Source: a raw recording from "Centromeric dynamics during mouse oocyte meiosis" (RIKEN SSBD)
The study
The authors film living mouse oocytes in meiosis to follow SUMO, PIAS ligases, Sgo2 and PP2A at centromeres, and centromeric cohesion.

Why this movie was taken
It is one recording of a set following tagged SUMO2 and SUMO3, in conjugatable (gg) or non-conjugatable (ga) forms. Going by the folder name, this oocyte expresses conjugatable SUMO3 (gg). Green is the tagged SUMO; magenta is not named and is probably H2B-mCherry (chromosomes). Each frame is a maximum projection of 10 confocal planes 2.7 µm apart, so depth is lost and overlapping signals may lie at different heights. 15 frames, about 9.41 min apart, 0 to 131.7 min; 0.085 µm per pixel, field 30 µm, smaller than a whole oocyte. The stage at the first frame is not recorded, and no treatment is stated. It is probably one of two consecutive parts; which part is not stated. Whole-field jumps are probably microscope re-centring. Frames are smoothed, with one fixed contrast per channel; bleaching is uncorrected, so dimming alone is not evidence of biological loss. The recording was not chosen for what it shows and may be uneventful.
Question the movie was meant to answer (inferred): where is conjugatable SUMO3 in the oocyte relative to the magenta signal, and does its distribution change over time?

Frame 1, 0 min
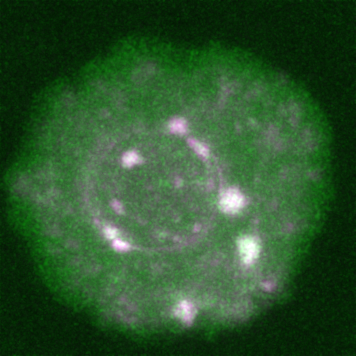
This is a fully grown mouse oocyte at the germinal vesicle stage of prophase I: its intact nucleus, the germinal vesicle, nearly fills the field as a SUMO3-rich body about 27 µm across, roughly four times brighter than the surrounding cytoplasm. An intact envelope does not show whether the arrest is still held or has just been lifted. Within the nucleus, a rim of probable H2B-labelled chromatin encircles a sphere about 11 µm wide, most likely the compact nucleolus. Much chromatin still lies elsewhere as patches and clumps, so this is an intermediate configuration on the way to a surrounded nucleolus, the arrangement that in other work accompanies transcriptional silencing and meiotic competence (PMC10380668).

The brightest chromatin clumps, some against the nucleolus and others toward the nuclear edge, are probably chromocentres, where pericentromeric heterochromatin of several telocentric chromosomes clusters. SUMO3 is concentrated on most of them, but unequally: two are especially SUMO-rich, one against the nucleolus and one farther out. Endogenous SUMO likewise gathers on pericentromeric heterochromatin in mouse oocytes (PMC9194678). The diffuse nucleoplasmic pool probably mixes free SUMO3 with conjugates.

SUMO3 ending in diglycine can be attached to target lysines by E1, Ubc9 and ligases such as PIAS proteins, and removed by SENP proteases. Overlap alone cannot prove conjugation here; that needs the non-conjugatable form, and the projection may superimpose separate structures. The movie tests whether this enrichment persists or shifts, particularly if the oocyte resumes meiosis, when the envelope would break down and the chromosomes condense.

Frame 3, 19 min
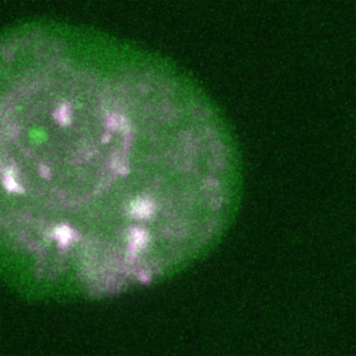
The oocyte's germinal vesicle is still intact: SUMO3 is concentrated within a nucleus sharply set off from the cytoplasm, the nucleolar chromatin rim persists, and no chromosomes have condensed. The nucleus is nevertheless mobile. Its outline, lobed at 0 min, is smoother and more tapered now, and chromocentres beside the nucleolus shift around it. Two of them close from about 4.3 to 2.7 µm apart, while one of these, which abutted the rim, now lies 2 to 3 µm from it. Rotation or tilting of the nucleus, perhaps with agitation by the cytoskeleton, could explain this without chromatin detaching.

SUMO3 also forms foci without matching chromatin, overlying the nucleolus in projection: a small bright one (0.6 µm) and a fainter one at 9 min, then a broader one about 1.3 µm across with a fainter neighbour at 19 min. Endogenous SUMO forms dots in the nucleolus of growing mouse oocytes (PMC9194678), so these may be similar bodies; whether the later foci are the earlier ones is unclear. One of the two SUMO-richest chromocentres, the outer one, lost about a third of its excess SUMO3 by 9 min and now resembles its neighbours, while its chromatin signal barely changed. That favours local SUMO turnover, or a separate SUMO body that overlay it at 0 min and moved off, over a mere change of viewing angle.

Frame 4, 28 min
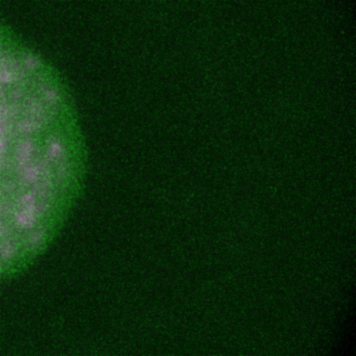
The oocyte's nuclear envelope is still a working barrier: the visible part of its germinal vesicle holds SUMO3 far above the cytoplasmic level behind a smooth, sharp border. Meiosis has therefore not passed envelope breakdown, although its resumption may already have been triggered. The nucleus now lies about 13 µm further out of the field. The cytoplasm falls to black at a far corner, probably the oocyte's edge coming into view, which favours drift of the whole cell or a stage shift over nuclear migration.

Only the nuclear periphery can be read. It contains small, faint chromatin patches with little distinct SUMO3 enrichment, inside a thin SUMO3-containing margin that has little chromatin signal. This margin is about 1 µm deep on average and was already there at 0 min. It fits decondensed chromatin in the outer nucleoplasm and a freely distributed SUMO3 pool, although projection could exaggerate it. The bright chromocentres, nucleolar rim and chromatin-free SUMO3 foci are out of view, so their absence does not show deSUMOylation or dispersal.

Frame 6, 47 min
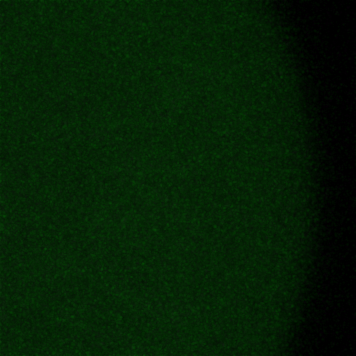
The oocyte has probably just broken down its germinal vesicle, out of view: cytoplasmic SUMO3 steps up by about a fifth between 38 and 47 min, after drifting slightly downward before. The rise is the same at every depth from the cell edge, and the probable H2B signal in the cytoplasm rises in step, as release of free histone would predict. A nucleus about 26 µm across holding four times the cytoplasmic SUMO3 level, emptied into a cell about 66 µm wide, would raise the cytoplasm by about 20%. A changed focal level could also brighten both signals, so breakdown remains an inference.

At 38 min the envelope was intact, since the remaining nuclear cap kept SUMO3 well above the cytoplasm behind a smooth border. By then chromatin had withdrawn from much of the outer 2 to 3 µm, leaving a compact patch, a diffuse zone and chromatin-poor, SUMO3-rich nucleoplasm. This could be chromatin gathering before breakdown, but a turned nucleus or different imaged depth is also possible; sister oocytes in this set show such chromatin-poor sectors throughout the half hour before breakdown.

Now only dim, even cytoplasm is visible, ending at a broad convex boundary. This supports the reading that the dark corner lay beyond the oocyte's edge. The cell has shifted by about 5 µm, just enough to carry the nuclear cap out of the field, so the cap's disappearance alone does not show breakdown.

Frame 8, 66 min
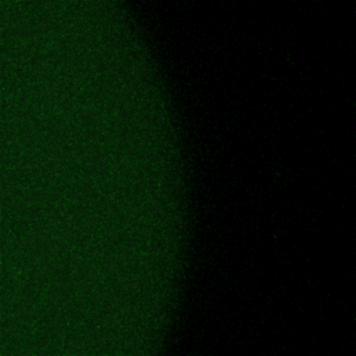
The oocyte shows no further change in state over this interval; it has moved further out of the field, leaving only an outer crescent of cytoplasm. Its edge retreats about 11 µm, mostly by 56 min, in the direction in which the germinal vesicle left. The edge stays smooth and convex, so cell drift or stage movement is more likely than shrinkage or a cortical contraction. Its curvature fits a cell roughly 60 to 80 µm across, as expected for a mouse oocyte.

In this outer region SUMO3 remains dim and even right up to the edge, with no obvious cortical band or persistent foci, which suggests a freely diffusing pool, although weak conjugates on scattered proteins would look the same. The cytoplasmic level reached at 47 min is held, even though a different part of the cell is now in view. That fits nuclear SUMO3 already mixed through the whole cytoplasm, and weighs against a local brightening. With no nucleus or chromosomes in view, the meiotic stage is still not seen directly.

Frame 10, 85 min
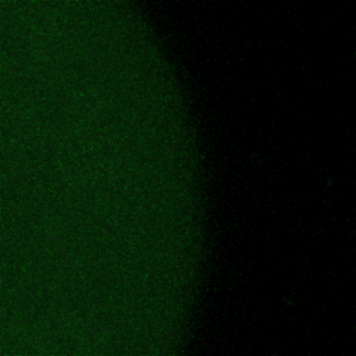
The oocyte shows no visible change of state: only its outer cytoplasm is in view, and SUMO3 there stays dim and even up to the edge, with no cortical band or lasting foci. The edge retreats by about 1 µm by 75 min, then advances by about 2 µm by 85 min, keeping its smooth, convex curve throughout. This reversal supports small drift of the cell or stage and weighs against progressive shrinkage. A slight change in cell shape cannot be excluded, but no local bulge or furrow suggests active cortical contraction.

The cytoplasmic level still stays where it settled at 47 min. A steady raised level is what a single earlier release of nuclear SUMO3 would leave, so it is no argument for an intact germinal vesicle; bleaching or focal shifts could still mask small changes. Chromosomal SUMO3 and the chromosomes themselves remain unreadable.

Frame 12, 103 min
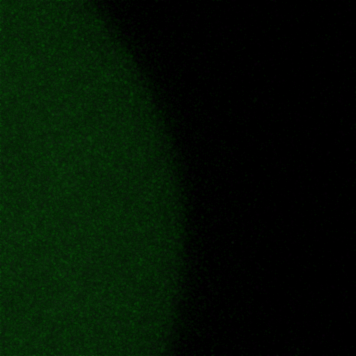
The oocyte shows no visible change of state: the cytoplasm in view still holds dim, even SUMO3 at the level reached earlier, with no cortical band or lasting foci. The cell has moved again rather than remodelled. By 94 min its edge has retreated by about 1.5 µm at its most protruding point and by nearly twice that on one flank, and it barely moves afterward.

That unevenness could suggest local cortical contraction, but the crest of the curve also slides about 2 µm along the edge. The same smooth arc, shifted obliquely, therefore accounts for most of the difference. A brief cell drift or stage shift is the simplest explanation, and a slight roll or shape change would be hard to exclude.

The chromosomes, which have probably lost their nuclear envelope by now, remain out of view, so SUMO3 on chromatin cannot be assessed and the meiotic stage rests on the earlier rise in cytoplasmic SUMO3.

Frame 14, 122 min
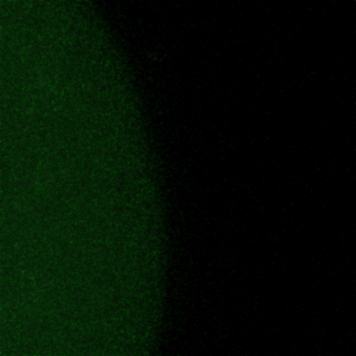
The oocyte's outer margin changes position and outline slightly, while its SUMO3 distribution stays the same: a dim, even cytoplasmic pool reaching the edge without a cortical band or lasting foci. The edge at its most protruding point retreats by about 1 µm by 113 min and somewhat less again by 122 min, and the crest slides first one way along the margin, then back. One flank hardly retreats, and by 122 min the arc looks flatter than before.

A pure sideways drift explains this less well than it explained the earlier shifts. A slight roll, a changed focal level or a mild flattening of the cell, perhaps through altered cortical tension or contact with the zona pellucida, is possible. The edge remains smooth, with no clear furrow or bulge, so there is no sign of polar body formation here.

The cytoplasmic SUMO3 level stays within a few percent of its earlier raised value, so nothing suggests a second release or re-import into a nucleus. Chromosomes remain out of view, so the meiotic stage is still not seen directly.

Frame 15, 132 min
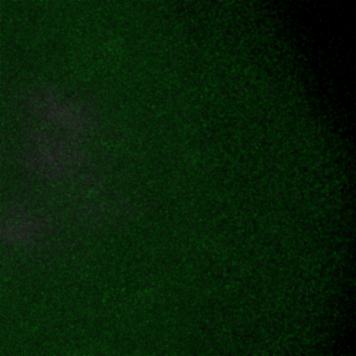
The oocyte has very probably resumed meiosis and broken down its germinal vesicle. About 15 µm more of the cell has entered the field, most likely by microscope re-centring, and probable chromatin reappears as several faint, blurred patches spread over at least 14 µm and cut by the field edge, centred roughly 25 µm inside the cell edge. No SUMO3-rich body or nuclear border surrounds them: SUMO3 there is as dim as in the cytoplasm beside it. Defocus alone does not explain this. If the earlier nucleus were intact and blurred enough to leave this much chromatin signal, its SUMO3 should still raise the local level by nearly half, and no rise is detectable.

Breakdown most likely fell between 38 min, when the envelope was last seen intact, and 47 min, when cytoplasmic SUMO3 had stepped up. Three sister oocytes from this recording set broke down slightly earlier, between 19 and 38 min, and their chromatin likewise kept little SUMO3 above the cytoplasm afterward.

The patches are probably condensing or condensed chromosomes lying away from the imaged planes. The blur hides their form and any centromeric SUMO3, so the lack of enrichment does not show that centromeric proteins are deSUMOylated.

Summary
A fully grown mouse oocyte at the germinal vesicle stage keeps SUMO3 concentrated in its nucleus, about fourfold above the cytoplasm, from 0 to 38 min. Nuclear import and retention probably maintain this pool, while SUMO ligases and SENP proteases would set how much is conjugated on chromatin. At 0 min SUMO3 is enriched on most bright chromatin clumps, probably pericentromeric chromocentres, several of them against the nucleolus. By 19 min these have shifted within an intact nucleus.

The nucleus leaves view between 38 and 47 min as the cell or stage moves about 5 µm. In the same interval cytoplasmic SUMO3 steps up by about a fifth and stays up, as expected if the nuclear pool emptied into the cytoplasm. From 47 to 122 min only outer cytoplasm is readable, with dim, even SUMO3 up to an edge that shifts slightly without a furrow or bulge.

At 132 min faint, blurred probable chromatin reappears with no SUMO3 glow around it. Germinal vesicle breakdown, most likely between 38 and 47 min, explains both observations. Neither breakdown nor chromosome condensation was seen directly.

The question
The movie answers this partly. From 0 to 19 min, SUMO3 fills the nucleoplasm far above the cytoplasmic level and overlaps most bright chromatin clumps, though some foci lack matching chromatin. The frames at 28 and 38 min confirm nuclear retention but show only the nuclear periphery.

Distribution does change: the nuclear pool is probably released at breakdown, and by 132 min SUMO3 around the chromatin is no brighter than in the cytoplasm. Three sister oocytes show this loss directly, breaking down between 19 and 38 min. Frames from 47 to 122 min contain no chromatin here, and the last is too blurred to show centromeric SUMO3. Dependence on conjugation cannot be judged without the non-conjugatable form.

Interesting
1. The cytoplasmic rise at 38 to 47 min (about 19% at every depth from the cell edge) matches the roughly 20% predicted from the nucleus's size and SUMO3 level in a 66 µm cell. Most nuclear SUMO3 may therefore be soluble enough to disperse within minutes. I am fairly confident of the rise and less so of its cause, since a focal change could contribute. Filming the whole cell through breakdown would test it.

2. Two chromocentres are especially SUMO3-rich at 0 min, and the outer one loses about a third of its excess by 9 min while its chromatin signal barely changes. SUMO turnover may differ between clusters, or a separate SUMO body may have overlain it; bright spots near saturation and coarse planes limit confidence. Photobleaching recovery on single chromocentres, with finer sections and SENP or PIAS perturbation, would test this.

3. SUMO3 forms foci without matching chromatin at 9 and 19 min, overlying the nucleolus in projection. Similar foci occur in three sister oocytes, and in them a chromatin-free focus outlasts envelope breakdown, so I am confident they are real, though not of their identity or persistence here. Mouse oocytes normally lack PML bodies but show SUMO dots in the nucleolus that contain proteins usually found in PML bodies (PMC9194678). Faster imaging, staining for such proteins (DAXX, ATRX), and the non-conjugatable form would help.

4. From 0 to 28 min the nucleus has a thin SUMO3-containing margin, about 1 µm deep on average, with little chromatin; by 38 min chromatin is sparse deeper in parts of the visible cap. Chromatin may be gathering before breakdown. Confidence is low, since nuclear turning, projection and focus could create it. Lamin and DNA staining in single planes would test it.

